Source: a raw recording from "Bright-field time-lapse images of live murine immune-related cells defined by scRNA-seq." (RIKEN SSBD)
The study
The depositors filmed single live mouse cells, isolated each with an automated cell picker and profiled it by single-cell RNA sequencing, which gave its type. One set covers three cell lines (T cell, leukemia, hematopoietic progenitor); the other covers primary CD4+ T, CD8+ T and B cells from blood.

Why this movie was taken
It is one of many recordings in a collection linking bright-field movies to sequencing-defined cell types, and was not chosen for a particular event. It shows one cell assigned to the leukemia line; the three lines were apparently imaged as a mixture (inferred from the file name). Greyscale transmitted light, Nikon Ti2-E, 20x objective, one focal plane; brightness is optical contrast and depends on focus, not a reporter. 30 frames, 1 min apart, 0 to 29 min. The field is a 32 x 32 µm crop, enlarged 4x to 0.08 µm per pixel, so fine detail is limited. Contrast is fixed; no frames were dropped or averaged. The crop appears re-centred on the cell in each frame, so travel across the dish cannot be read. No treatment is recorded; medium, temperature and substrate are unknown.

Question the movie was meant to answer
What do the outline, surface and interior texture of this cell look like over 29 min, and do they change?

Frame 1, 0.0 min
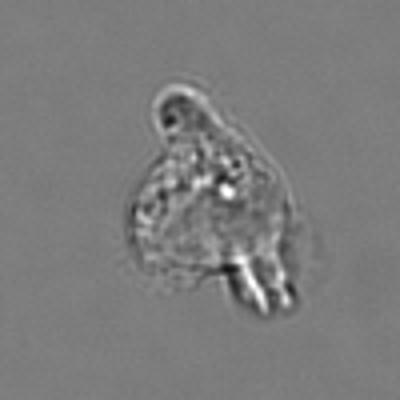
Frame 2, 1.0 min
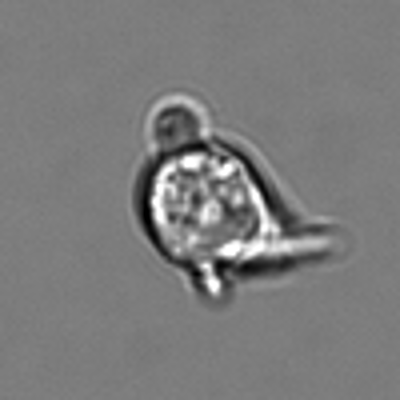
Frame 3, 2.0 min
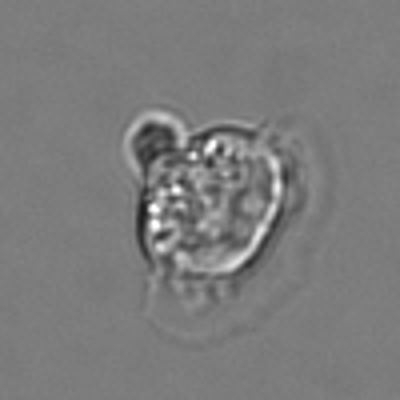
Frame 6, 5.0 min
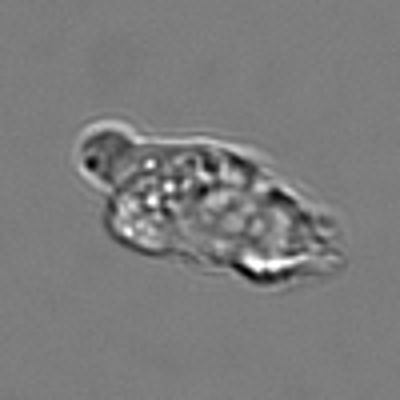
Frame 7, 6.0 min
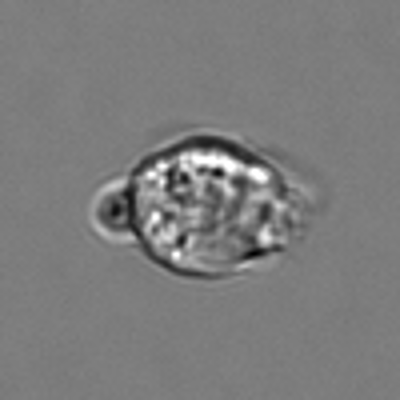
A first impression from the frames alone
A lasting lobe that admits almost no granules but carries one compact inclusion. Seen: a 4-5 µm lobe is recognisable throughout, though flattened at 7, 18 and 22 min. Granules crowd at its base, most clearly lined up at 9 min, but stay out even when the neck looks broad (8, 9 and 11 min). One dark inclusion about 1 µm across is inside in nearly every frame. Known: blebs usually retract within minutes, and uropods normally contain organelles. Inference: this is neither an ordinary bleb nor a typical organelle-filled uropod. A cytoskeletal filter at the neck could retain one organelle and exclude the rest. A stably attached cell fragment, such as a post-division remnant or apoptotic body, is a rival; the smooth outline running into the body at 8, 11 and 29 min argues against it but does not exclude it.

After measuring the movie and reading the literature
A leukemia cell's lasting, nearly granule-free rear knob
In all 30 frames this one mouse leukemia cell carries a small smooth knob opposite its ruffled front, with almost no visible granules inside but usually one dark speck; the knob is most likely an ordinary rear tail (uropod), and a filter at its neck was not and could not be tested.

The proposed filter needs granules tracked at the neck, and the choice between tail and attached fragment needs dye exchange or a membrane stain. None can be done here: frames are a minute apart, in one focal plane, without markers. The mechanism is therefore untested, and what follows concerns one cell.

That cell carries a smooth knob in 30 of 30 frames, mostly 3.3-4.0 µm across inside its bright rim. It lies opposite the hand-marked front in every frame (median 162°), and no shift of the front series in time matches this (0 of 29). Late in the movie knob and front turn together. That is how a uropod, the rear tail of a migrating white blood cell, behaves; a dragged remnant would too.

Visible granules are scarce in it: 0.034 bright spots per µm², against 0.26 in the body and 0.39 at its base. The measured disc is empty in 24 of 27 frames, where body discs at matched depth would be empty in 11.5-12.9. Three results limit this. Counting rim and inclusion removes most of the difference, and texture is only 15% lower. Blurred planted granules are found only 33-57% of the time, so defocus could hide weak ones. Only one frame, 15 min, seems near focus; there the knob is smoother than all 60 body discs. Enlarging 3-4 fold small details and the fixed contrast could blur or clip specks but would not create the knob; re-centring hides travel, and no frames were averaged or dropped.

A speck about 1 µm wide is clearly off-centre in 14 of 27 measured frames, weak in four, merged in one and bright at 15 min. That it is one lasting body is inferred.

Five other movies were opened. One leukemia cell has a lasting knob, so 2 of 4 leukemia cells do; a third has a broad recurrent lobe; the fourth is round, as is the T-line cell; the progenitor has transient lobes. Granule depletion is strong in one, partial in one and absent in one of the three lobed leukemia cells. The full finding, with one inclusion, repeats in 0 of 5.

An ordinary uropod is most likely (about 75%), an attached fragment next (about 15%), a filter about 5%. The nearest opened paper shows stable uropods in T-leukemia cells (PMC2808253). In other opened papers vesicles or lysosomes gather in the uropod (PMC9763939; PMC13503823; PMC8184920). What is left as new is a knob with few visible granules and one speck, in a single cell. The record reports none of it.

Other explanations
1) Attached fragment, apoptotic body or post-division remnant (about 15%). FOR: round, smooth, similar size in most frames, own inclusion; cargo dragged behind would also sit and turn opposite the front. AGAINST: smooth outlines and stretching at 8, 9 and 11 min and the tapering neck of the knob in plate11_21. Needed test, dye exchange or a membrane stain, cannot be run.
2) Selective filter at the neck (about 5%). Needed tests: granule tracks at the neck at second-scale intervals and a block of actin or myosin; neither can be run, and granules were not tracked. FOR: depletion in this cell. AGAINST: depletion partial in one and absent in another of the 3 lobed leukemia cells. Tethering in the body, narrow geometry or cortex filling the knob would look the same.
3) Focus alone (about 4%). FOR: dark interior with bright halo; inclusion inverts at 15 min; blurred plants recovered only 33-57%. AGAINST: at 15 min, when the lobe has least contrast and seems nearest focus, its texture is below all 60 body discs (s.d. 8.2 vs mean 14.8); that is one frame.
4) Transient bleb (about 1%): seen in 30/30 frames, fixed rear position.

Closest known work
NEAREST OPENED: PMC2808253 (excerpts): CCRF-CEM T-leukemia cells with lamellipodium and stable uropod after CXCL12; microtubule loss gives transient small uropod-like protrusions and blebs. Same: lasting rear protrusion opposite a ruffled front. Differs: human, stimulated, on ICAM-1; passages read do not describe granule content.
PMC9763939 (excerpts): confined MEC-1 CLL cells with pronounced uropods where Rab11 vesicles accumulate; content opposite to this knob.
PMC13503823 (excerpts): endo-lysosomes at the uropod of migrating T cells; opposite content.
PMC8184920 (excerpts): lysosomes at the uropod of migrating dendritic cells; opposite content.
PMC7010256 (excerpts): spontaneous polarisation with uropod in CLL cells (10-38%, abstract).
PMC8253594 (not opened, abstract): cofilin-1 at leader-bleb necks; no organelle filter in the abstract.
LEFT AS NEW: only the low visible granule count with one retained speck, in one cell.

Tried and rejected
First spot count gave infinite body values and inflated counts, apparently because the peak finder altered its input; discarded and redone. The redone count, rim and inclusion included, showed almost no depletion; masked smaller discs and depth-matched body discs show it.
Central diffraction spot as the inclusion: rejected for 14 of 27 frames, open otherwise.
Blurred plants: recovery 33-57%, a result against reading absence of spots as absence of granules. Recovery at half amplitude may include chance hits; no zero-amplitude control was run.
Chance opposition of knob and front: rejected (0 of 29 shifts).
Depletion as a rule of the line: rejected. plate11_21 dark spots are dominated by the rim of its small knob.
Searches for organelle exclusion at bleb or uropod necks, hand-mirror cells and granule-free knobs found no direct match.
Not run: granule tracking, formal opposition test in plate11_21.

